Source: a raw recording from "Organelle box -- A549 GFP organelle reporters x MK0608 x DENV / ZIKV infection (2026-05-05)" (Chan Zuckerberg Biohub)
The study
Live human lung adenocarcinoma cells (A549), each well with one GFP organelle marker and one mCherry virus reporter, are imaged with or without dengue or Zika virus, and with MK0608 (blocks viral genome replication) or its solvent DMSO.

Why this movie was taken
One of 16 fields of the uninfected, DMSO-only control, to compare with the drug-treated and Zika-infected wells; not picked for any event. Top left: GFP-SEC61B (endoplasmic reticulum). Top right: label-free phase, one plane. Bottom left: mCherry pAL17, a Zika translocation sensor; from general knowledge, such sensors sit in the endoplasmic reticulum and enter the nucleus when cut by the viral protease. Bottom right: merge, GFP green, mCherry magenta. Spinning-disk confocal, 0.353 µm per pixel. Only 4 frames, at 0, 6, 12 and 18 h after the first, so cells may move, divide or detach unseen. GFP is a maximum projection that may not span the cells' full depth. Fluorescence is shown reduced in size, at fixed contrast with gamma 0.7; the brightest parts can saturate. No bleaching, drift or focus correction. Fields of a well may overlap.

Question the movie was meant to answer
Without virus or drug, how do the cells, the ER marker and the sensor look, and does anything change over 18 h?

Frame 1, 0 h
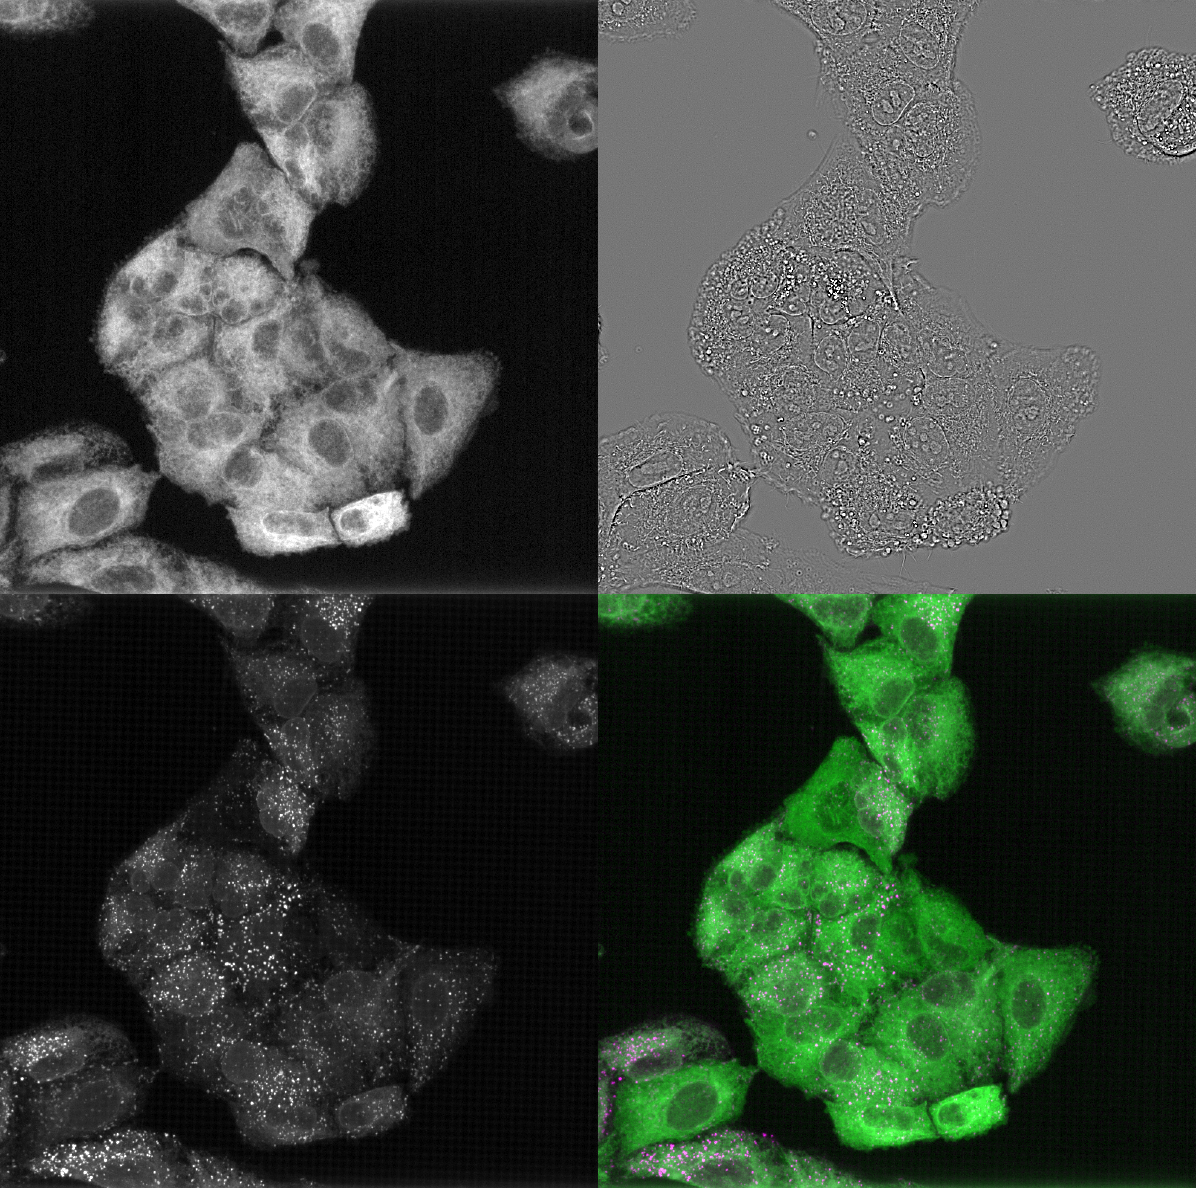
These A549 cells are lung epithelial tumour cells growing as a cohesive island with open substrate around it, and they set the baseline for the infected and drug-treated wells. SEC61B is a small membrane subunit of the ER translocon, the channel through which new secretory and membrane proteins enter the ER. Its GFP tag therefore outlines the nuclear envelope and the ER, the membranes that flaviviruses remodel to replicate. The sensor should stay tethered there until viral protease frees its mCherry to enter the nucleus, as in a published reporter of this design (PMC9640912); without virus, no such cleavage is expected.

Most cells look well spread and attached. ER fills their cytoplasm, dense around the nuclei and more lace-like at thin margins, while nuclei remain dimmer. One cell has bright lines across its nuclear region, probably folds of the nuclear envelope. Several crowded cells show clusters of dim compartments. Phase shows nuclear outlines with nucleoli among them, and faint sensor rims follow some, so at least some are lobed or multiple nuclei rather than vacuoles. Two compact neighbours at the island's lower edge have the strongest SEC61B signal, from higher expression or from ER packed into a less spread cell.

The sensor varies between cells and shows two pools. A weak one follows the ER lace and the nuclear rims, as tethering predicts. The brighter one is cytoplasmic puncta, which may be lysosomes, where mCherry stays fluorescent (PMC3931630), or aggregates. Many nuclei carry a faint haze but none stands out strongly, so later nuclear signal must be judged against this background.

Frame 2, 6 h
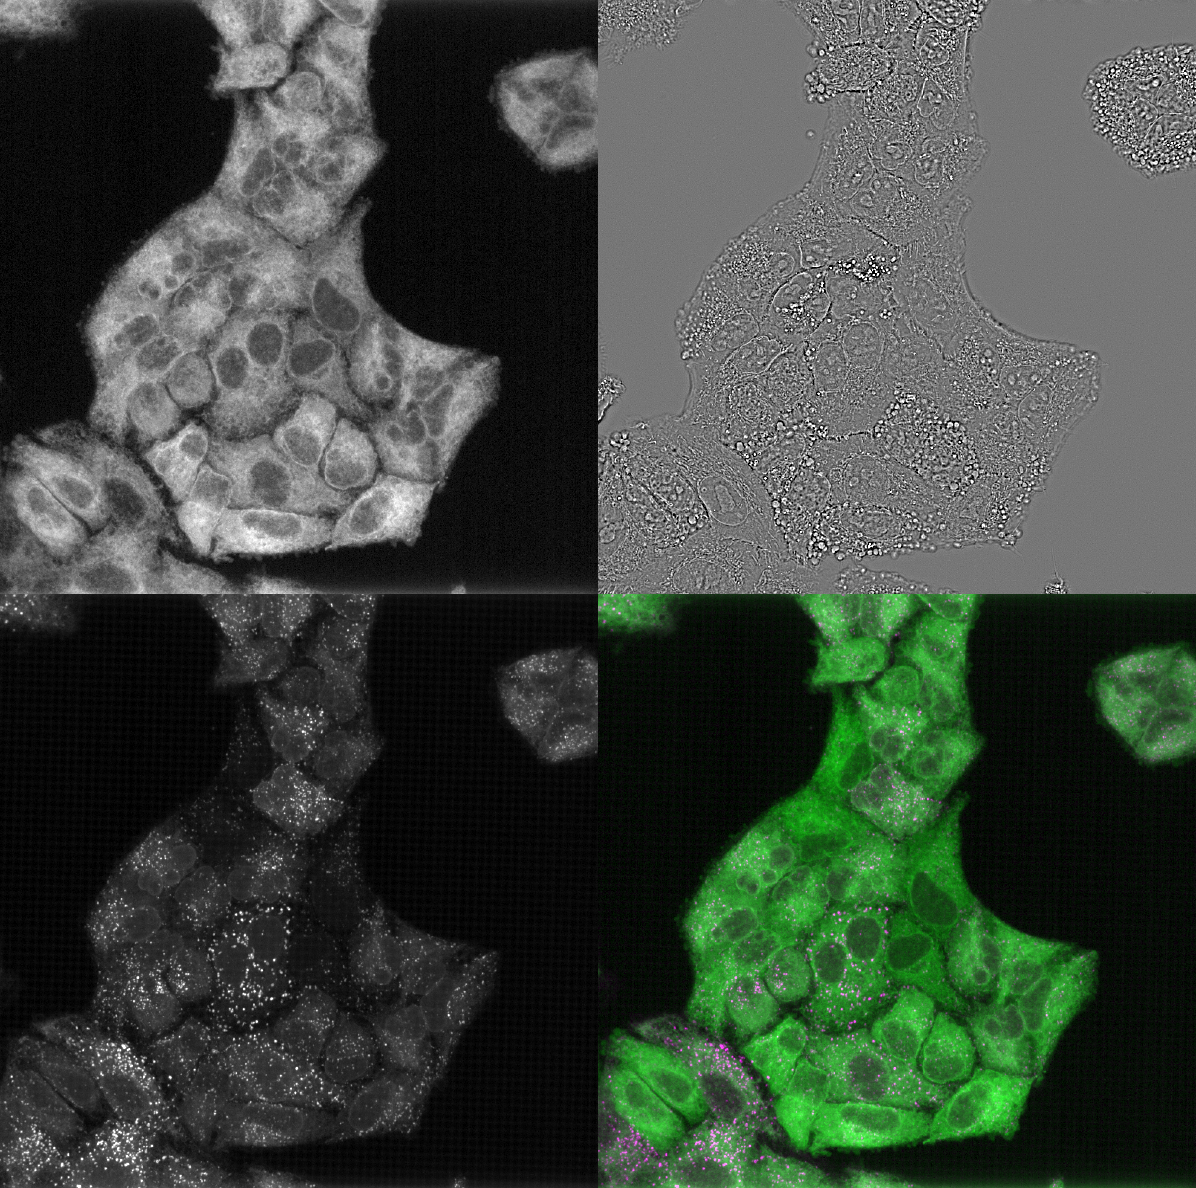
The cells are actively migrating and probably proliferating, as uninfected A549 cells should. The island has rearranged so much in 6 h that many cells cannot be matched, and cells now cover about 53% of the field, up from 47%. Cells have filled in its narrow waist, and its lower side has closed most of the gap to the neighbouring group, with edges advancing while contacts hold.

Small, domed, paired cells now sit low in the island, and two similar cells lie side by side in the neighbouring group, roughly where one large cell was. Their nuclei measure roughly 55 and 75 µm² against about 200 µm² for the large cell, and all three have little sensor. These are probably new daughters, though no mitosis was caught and migration could also bring such cells together. The compact bright pair at the lower edge has apparently spread and dimmed, the brighter cell by at least a quarter. Packing of ER in a less spread cell therefore probably explains much of its earlier signal, although it is still brighter than most.

Nuclei in several cells appear as clustered compartments with faint sensor rims and nucleoli, which marks lobed or multiple nuclei. The isolated body at the field edge, once pointed, now shows radiating SEC61B lines and a cleft, so it is more likely a tight cluster of cells than one multinucleate cell. The central, puncta-rich cell looks binucleate. SEC61B still marks a continuous ER, and the sensor remains punctate without strong nuclear accumulation, so there is no sign of protease-like cleavage.

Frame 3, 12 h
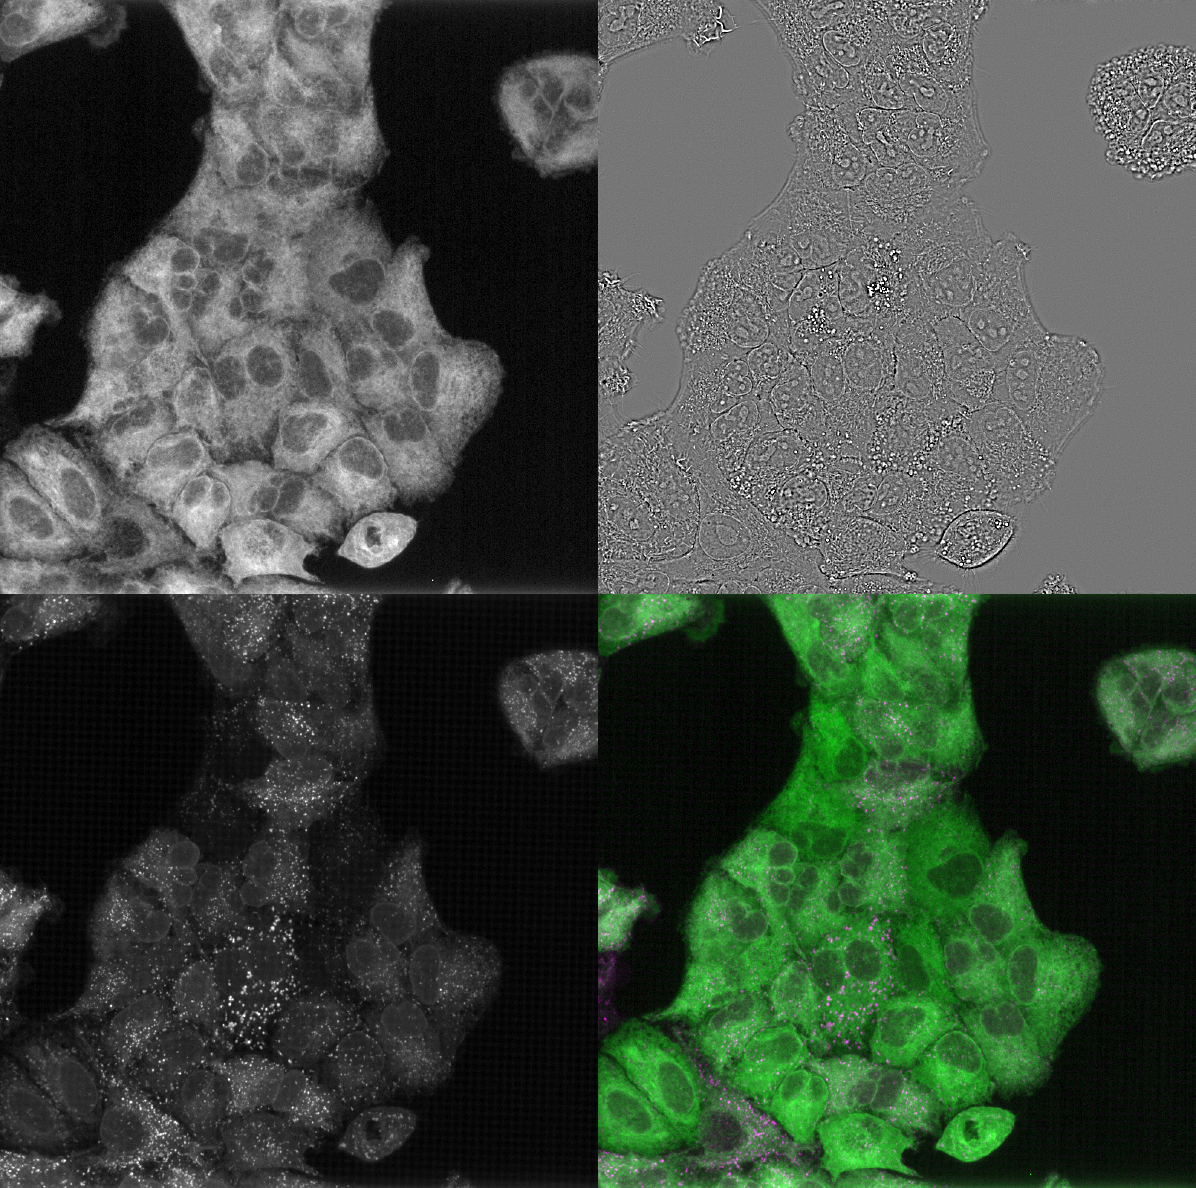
The control cells keep spreading and rearranging as a sheet, and one is very probably dividing. Cells now cover about 59% of the field. The island's waist has widened, its right side has replaced a pointed corner with a broad, rounded margin, and another cell has moved in from the left.

At the lower edge, a compact cell has separated from its neighbours, possibly one of the two bright edge cells seen at 6 h. Its SEC61B signal is strong around a small, ragged central area darker than other nuclei, and the sensor is missing from the same area. In phase it has a smooth, refractile border with fine retraction fibres and no nuclear outline or blebs. Mitotic cells keep ER out of the spindle and chromosome region in this way (PMC9066052), so it is most likely in mitosis, still pointed at its ends because it has not rounded fully. Early death is less likely but not excluded.

The central cell keeps its two nuclei, which supports true binucleation; its large sensor puncta still lie around and between them. The adjacent pair in the neighbouring group persists with larger, spread nuclei, as expected of daughters growing in G1. In the waist, the most sensor-rich cell has one wide nucleus with several SEC61B-rimmed lobes. Elsewhere the ER is unchanged, and the sensor gives only faint nuclear rims and haze, so cleavage still looks absent.

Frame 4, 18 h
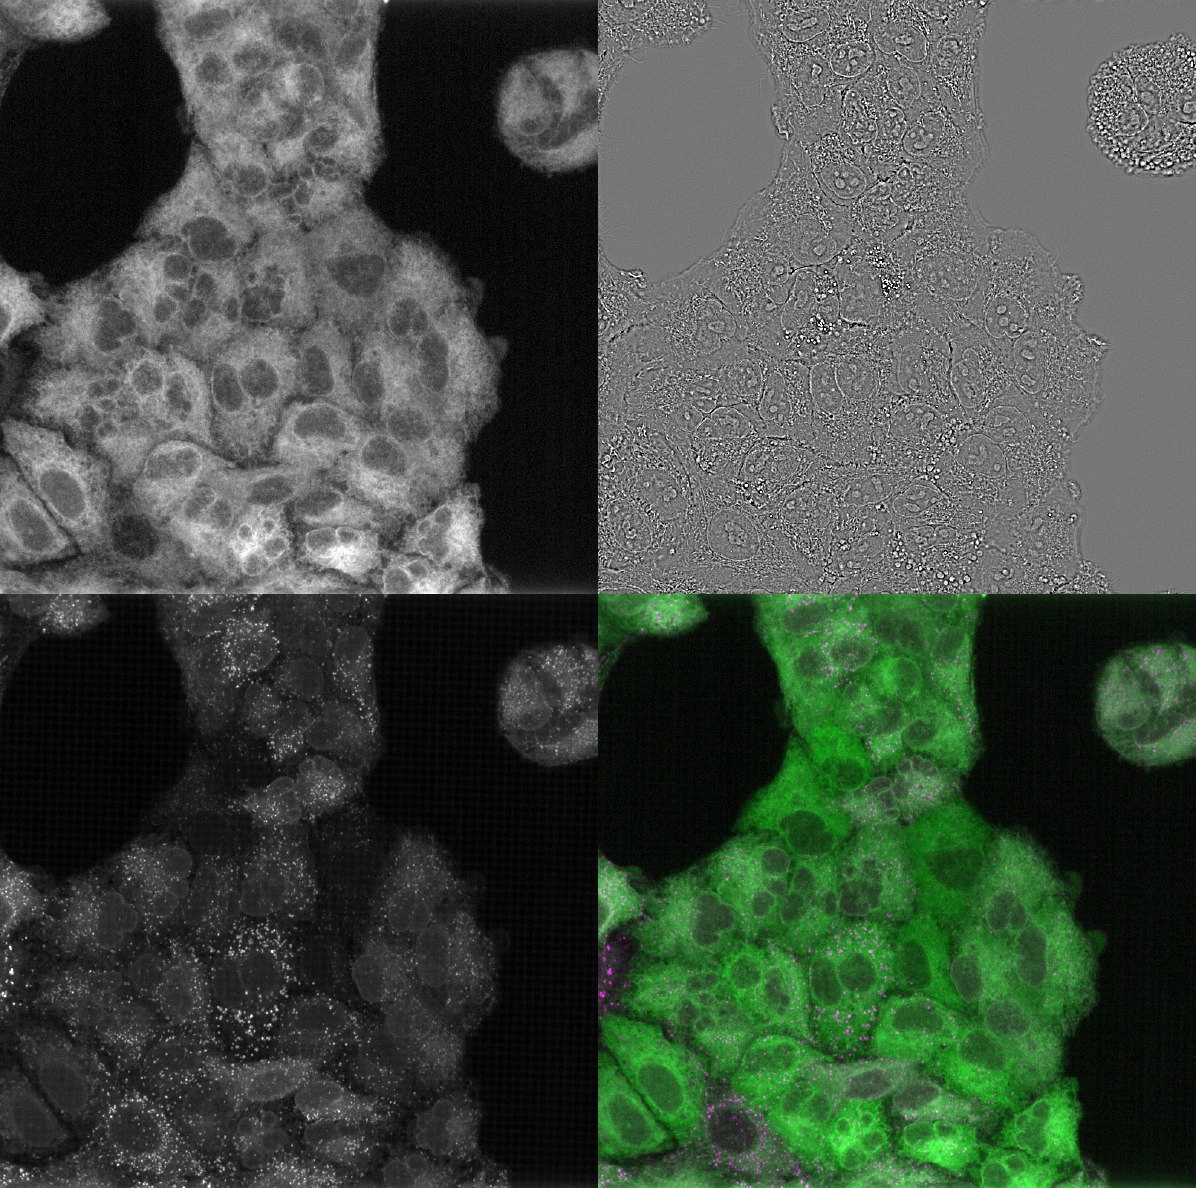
The uninfected sheet keeps closing its gaps and adding cells, and cells now cover about 67% of the field. The island's left flank now reaches the neighbouring cell, and its lower edge has filled with small cells strong in SEC61B. The compact cell is no longer recognisable, and no shrunken remnant is visible. Two compact cells near its former position could be its daughters, which fits mitosis rather than death, although migration or detachment remains possible.

In the waist, where one strongly sensor-positive cell lay at 12 h, two smaller ones now lie side by side, each with its own lobed nucleus. They are probably its daughters, since few neighbours carry so much sensor, but the division itself fell between frames.

Several lower cells, and a group on the left flank, contain clusters of small, SEC61B-rimmed compartments. Many carry a faint sensor rim and haze, and phase shows nucleoli on the left flank, so most are probably lobed or fragmented nuclei. Faulty chromosome segregation is one possible cause that nothing here reports, and a few of the smallest compartments could still be vacuoles. The isolated cluster has a rounder, smoother margin, so it has probably drawn in its protrusions.

The central cell remains binucleate, with sensor puncta around both nuclei. One elongated lower cell has mild sensor haze across its nucleus, much as a cell there did at 12 h. Over 18 h, cell arrangement and shape change greatly, while ER remains continuous and no convincing cleavage appears: the background for judging infected wells.

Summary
These A549 cells are epithelial tumour cells that spread, migrate and hold contacts, so their island behaves as a loose, growing sheet. SEC61B, part of the ER translocon, marks the ER and nuclear envelope. The sensor should stay ER-tethered unless viral protease cuts it.

At 0 h the island has a narrow waist and open substrate around it. By 6 h cells have filled the waist and nearly joined the lower neighbouring group, and small paired cells suggest recent divisions. At 12 h the right margin is broad and rounded, and a compact cell with a ragged centre free of both ER and sensor is very probably in mitosis. By 18 h the left flank meets a neighbouring cell, and small SEC61B-rich cells fill the lower edge. The compact cell is unrecognisable; two nearby cells could be its daughters. In the waist, one strongly sensor-positive cell has probably become two. No division was seen in progress to completion. Meanwhile the isolated body at the field edge, probably a tight cell cluster, goes from irregular to smooth and round. The ER stays continuous throughout.

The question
The movie answers this partly. Without virus or drug, cells remain mostly well spread with no clear death, and they cover 47, 53, 59 and 67% of the field in turn. SEC61B fills the cytoplasm and outlines nuclei in all four frames, and no lasting, sheet-wide ER reorganisation appears. Its typical brightness falls by about 13%, as it does in another field of this well, from cells thinning, dilution or bleaching. The sensor is mainly punctate and uneven between cells, with a weak ER-like pool, faint nuclear haze and faint nuclear rims in every frame. No strong nuclear accumulation appears, so there is no convincing cleavage. Smooth, bright sensor signal stays near 1% of the cell area here, but in two fields of the Zika-infected well it rises to 8-9% by 18 h as many nuclei fill. The sensor can therefore respond, and it did not here. A published reporter of this design also showed no nuclear increase without virus (PMC9640912).

What changes is cell arrangement, crowding and shape, from 0 to 18 h. Six-hour gaps prevent tracking most cells. One field cannot give the well's variability or show what drug or virus does.

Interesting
Many cells contain clustered SEC61B-rimmed compartments, already present at 0 h and conspicuous at 18 h on the left flank and lower edge. Faint sensor rims and haze, and nucleoli in phase, show that many are lobed or multiple nuclei, with fair confidence. Faulty division, perhaps worsened by imaging or reporter expression, is only a guess at the cause, and a few may be vacuoles. A live DNA dye, frames every few minutes and unimaged or parental controls would test this.

The central cell keeps two nuclei from 6 to 18 h, with large sensor puncta around and between them. It may have failed cytokinesis, and its puncta may be lysosomes. Binucleation is fairly certain, the rest a guess. A membrane dye and LysoTracker would help.

A few cells near the waist and right of centre have almost no sensor yet ordinary SEC61B, while one cell in the lower neighbouring group is rich in puncta but weak in SEC61B. Across the sheet the two signals still rise together modestly, partly because thicker regions show more of both. The exceptions could reflect independent transgene expression or sensor turnover. Confidence is low; per-cell quantification across all fields, corrected for thickness, would test it.

